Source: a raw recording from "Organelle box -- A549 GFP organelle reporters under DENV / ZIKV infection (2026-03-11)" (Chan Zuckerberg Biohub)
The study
Live human lung adenocarcinoma A549 cells, each well carrying one GFP-tagged organelle marker, were imaged in 3D every 6 h on a spinning-disk confocal in two uninfected wells, one Dengue-infected condition and one Zika-infected condition. For this marker there are 17 uninfected fields (wells A6, B6), 9 Dengue (C6) and 9 Zika (D6).

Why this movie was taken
It is one uninfected control field, from well A6, in a systematic collection for comparing organelles with and without virus; it was not chosen for any event. Left, GFP-tagged GOLGA2, a Golgi marker, as a maximum projection that may not span the full cell depth, shown with gamma 0.7, so the brightest parts can saturate. Right, label-free phase of the same field, one plane. Scale 0.353 µm per pixel. There are only 4 frames, at 0, 6, 12 and 18 h after the first; in the infected wells, filming began a few hours after virus was added. Cells may move, divide or detach unseen between frames. Bleaching, drift and focus are uncorrected, and fields of one well may overlap. Machine-predicted nucleus and membrane channels are not shown.

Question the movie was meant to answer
In uninfected cells, how are the GOLGA2 signal and the cells' appearance and number arranged over 18 h, and does anything change?

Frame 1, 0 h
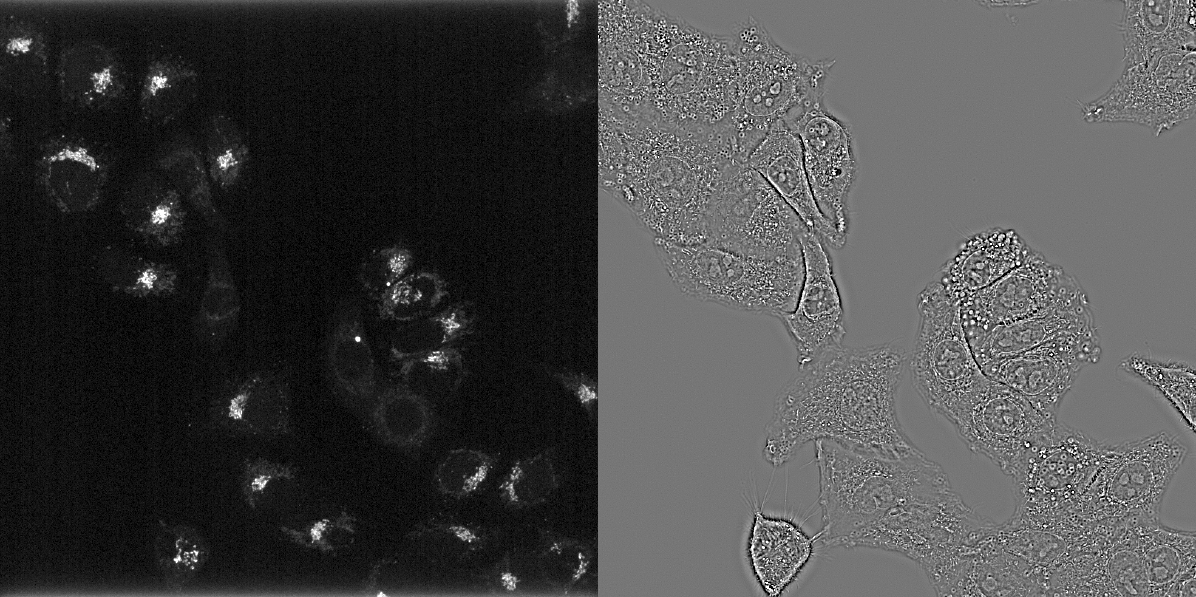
These A549 lung adenocarcinoma cells grow as epithelial islands, each cell carrying a Golgi that processes and sorts proteins arriving from the ER. GOLGA2 (GM130) is a matrix protein on the cytosolic face of the cis-Golgi, where it helps tether incoming vesicles and link stacks into a ribbon. In other mammalian cells, dynein gathers that ribbon along microtubules near the centrosome, and it comes apart in mitosis. Dengue and Zika virions mature through this pathway, so this uninfected well tests how much Golgi arrangement varies without virus.

At the start, most cells look to be in interphase: they are flat, with visible nuclei, and hold GOLGA2 in one compact, grainy cluster beside the nucleus, roughly 10 µm across, with fainter puncta around it. A minority already arrange it otherwise. One cell in the upper island stretches its Golgi into a crescent capping the nucleus, and one in the central island holds a loose loop of pieces with faint arms along the nuclear rim. A few cells, including slender ones at the upper island's edge, show only faint diffuse or perinuclear signal; they probably express little tagged protein, and that haze may be partly autofluorescence. One dim cell in the central island has a single bright dot, perhaps an aggregate. The contracted cell below, with thin fibres, holds coarser GOLGA2 clumps; it may be retracting or near division. About half the field is open substrate, which leaves room to spread and multiply.

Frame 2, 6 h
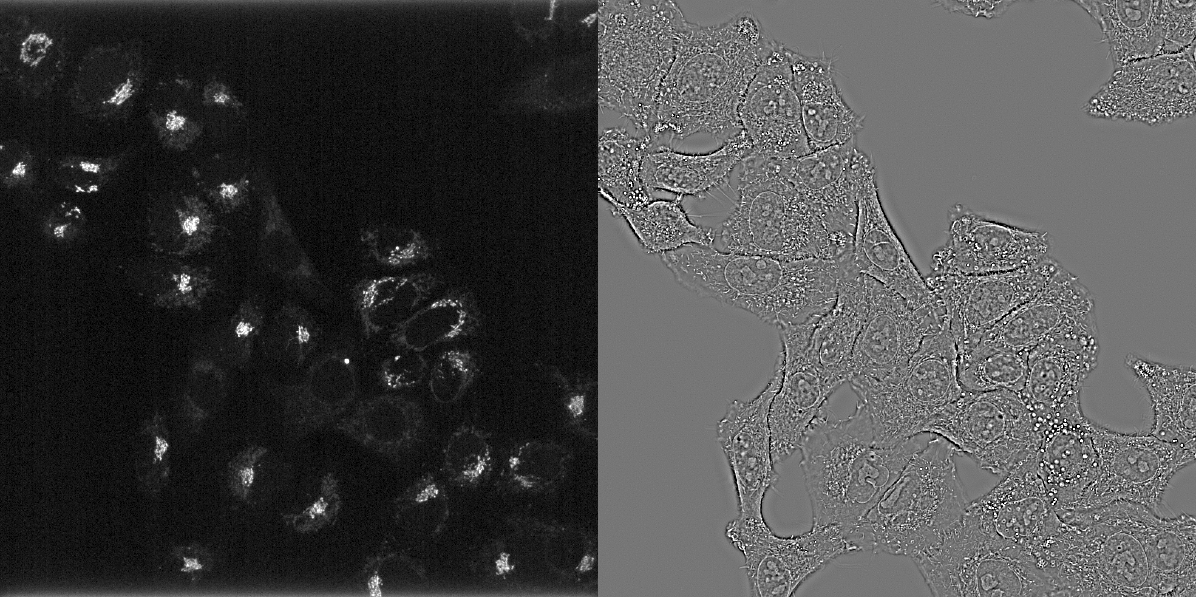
At least one cell has probably divided. Where the cell with the crescent Golgi lay, two small cells now face each other across a gap, each with a larger GOLGA2 cluster on its far side and smaller pieces toward its partner. In other mammalian cells, each daughter first rebuilds one Golgi element by the centrosome and a smaller one by the cytokinetic bridge, and the two then merge (PMC5879097). These therefore look like recent daughters; mitosis itself fell between frames.

Cells have also spread and moved into open substrate, so that the sheet now covers about 60% of the field rather than half and the upper and central islands join. Two cells with compact Golgi occupy the former gap, but whether they migrated or were born there is unclear. The contracted cell's site now holds a spread cell with a tighter Golgi cluster, which argues against death. A second narrow cell now lies just above it, so division is possible.

The central island has gone from four GOLGA2-bright cells to five, perhaps by another division. Several of their Golgi now extend around the nuclei, in pieces spanning up to nearly 20 µm, where only one was loosely looped before. One upper-island cell has rounded its Golgi into a small closed ring, while most cells elsewhere remain compact. In other mammalian cells the Golgi spreads around the nucleus in S phase and early G2 (PMC8834581), so cell-cycle stage is one possible reason for such variety without virus. Dim cells remain dim, and the lone bright dot persists, consistent with a stable aggregate.

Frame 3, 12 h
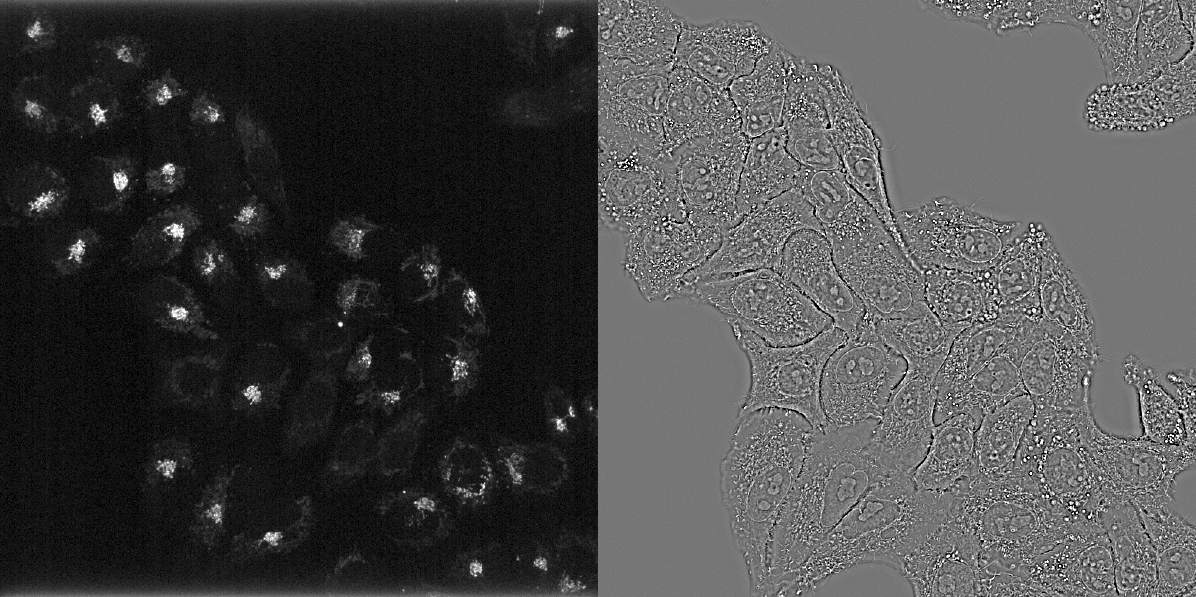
The presumed daughters have probably finished rebuilding their Golgi. Around their former site the gap has closed, and flat neighbouring cells each hold one main GOLGA2 cluster beside the nucleus, as expected if the twin clusters merged. Six hours of movement leaves individual identities uncertain.

In the central island, most Golgi that wrapped around nuclei at 6 h have given way to smaller, more compact clusters, mostly 7–11 µm across, so the extended form looks reversible rather than a sign of damage. Changing cell shape, crowding or cell-cycle stage could explain this, as could replacement by neighbours or daughters. One cell lower down goes the other way, its Golgi pieces now nearly encircling the nucleus.

Cells pack more tightly, the sheet covers about 65% of the field and gaps inside it have closed, with more Golgi clusters in the upper and central islands; division, migration or both could contribute. A dim cell near the upper right edge has pulled in and thickened, its blunt border crowded with droplets, while its neighbour has spread into the space, so the patch as a whole has not shrunk. In the right-edge group below, the single Golgi cluster gives way to two lobes joined by a thin strand, with another cluster beside it; division, a reshaped ribbon or an arriving cell are all possible. Dim cells and the lone dot persist.

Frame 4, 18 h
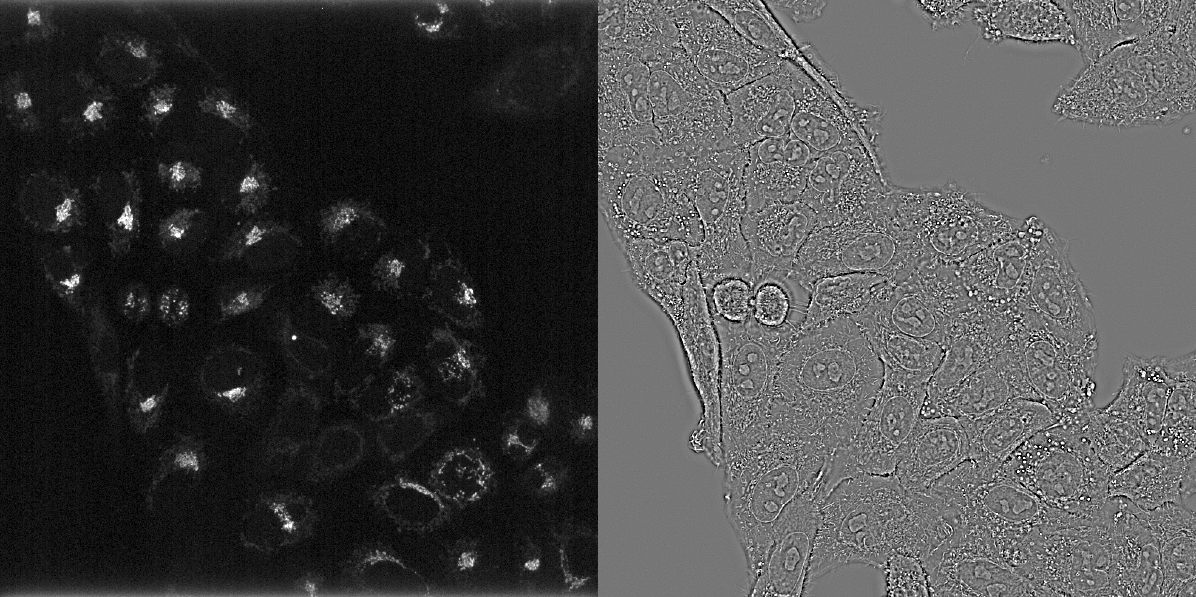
Division is now caught directly: just inside the sheet's margin, two small, rounded cells lie side by side, joined at a narrow contact, as expected in late cytokinesis. Neither has a compact Golgi yet. Each holds scattered GOLGA2 pieces around a dark centre, probably the reforming nucleus; the pieces form two loose groups in one cell and a broken ring in the other. In mammalian cells, Cdk1 phosphorylates GOLGA2 in mitosis, which helps block its partner p115 from driving vesicle fusion, so the Golgi disperses (PMC6754406); reversal lets fragments gather again. This supports the 6 h pair being daughters at a later stage. The parent was probably a nearby cell with a compact Golgi at 12 h.

A second pair may have formed at the sheet's right side. One large cell with its Golgi on one side of a big nucleus lay there at 12 h; two smaller cells now share a sharp border, each with a two-part GOLGA2 cluster. Recent division fits, though neighbours may have moved in.

Dispersal is not only mitotic, though: lower in the sheet, flat cells with intact nuclei keep or gain rings and crescents of GOLGA2, and a few central cells hold loose puncta, while most others stay compact. Cells along the right edge are flatter and more spread, so the thickened cell's retraction was apparently reversible. Slender, dim cells still line the sheet's edges, and the lone dot persists. Over 18 h these uninfected cells moved, divided and crowded together, without any field-wide Golgi breakdown.

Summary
GOLGA2 helps organise the cis-Golgi. In these uninfected A549 cells, most interphase cells keep it in one compact cluster beside the nucleus, about 10 µm across, and this lasts all 18 h. At 0 h the cells form loosely connected islands with open substrate between them. By 6 h the upper and central islands have joined, and a probable daughter pair, each with a split Golgi, lies where a cell with a crescent Golgi had been. Several neighbouring central cells also extend their Golgi around their nuclei. By 12 h the sheet is tighter, the pair's area holds single clusters, and most central Golgi look compact again. At 18 h two rounded cells, still touching near the sheet's edge, hold scattered GOLGA2 pieces, direct evidence of division; a second, less certain pair lies on the right side. In other mammalian cells, mitotic phosphorylation reversibly disperses the Golgi, which fits. Some flat lower cells carry rings or crescents, so interphase Golgi also vary. Dim cells and one bright dot persist.

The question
Partly answered. All four frames show mostly compact, juxtanuclear GOLGA2, with a minority of rings, crescents and loose clusters: mainly central at 6 h and lower in the sheet at 18 h. No field-wide breakdown or clear cell death appears. Cells with distinct GOLGA2 rise from a little over 20 at 0 h to nearly 40 at 18 h, while the area covered by cells rises only from about 50% to 71% of the field, so the sheet crowds as it spreads. Division contributes (clear at 18 h, probable at 6 h, possible at further sites), but cells crossing the field's edges prevent a growth rate. Six-hour gaps hide most mitoses and make lineages uncertain. Brightness trends are unreliable with bleaching and focus uncorrected. One field also cannot define the normal range. Another field of this well and one of the second uninfected well also show rings and crescents among compact Golgi, and the first shows rounded and mirrored daughter pairs, so these forms are not peculiar to this field.

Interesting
1. Neighbouring central cells extend their Golgi together at 6 h, after only one was loosely looped at 0 h, and most there look compact by 12 h. Shared crowding, tension or cell-cycle stage could drive this; in other mammalian cells the Golgi spreads around the nucleus in S phase and early G2 (PMC8834581), and the 0 h crescent cell probably divided within 6 h. Clustering is fairly clear; reversal within the same cells is only moderately likely. Image every 10 minutes with nuclear and cell-cycle reporters, then vary density.

2. A cell lower in the sheet, packed with refractile droplets, apparently persists through all frames while its GOLGA2 goes from one-sided to a near-complete ring by 12 h, still there at 18 h. Droplets may displace the Golgi, or stress or altered lipid handling may cause both. Identity is probable; the link is weak, because it rests on one cell and a droplet-rich cell in the central island kept a clustered Golgi at 0 h. Stain for lipid droplets, lysosomes and lamellar bodies, and score Golgi shape across fields.

3. Slender edge cells are often dim for GOLGA2. They may be low expressers, or edge state may alter expression or spread the Golgi thinly. The association is moderate, its cause unknown; some dim cells are broad and lie inside the sheet. Immunostain endogenous GOLGA2 alongside GFP and another Golgi marker, comparing edge with interior.

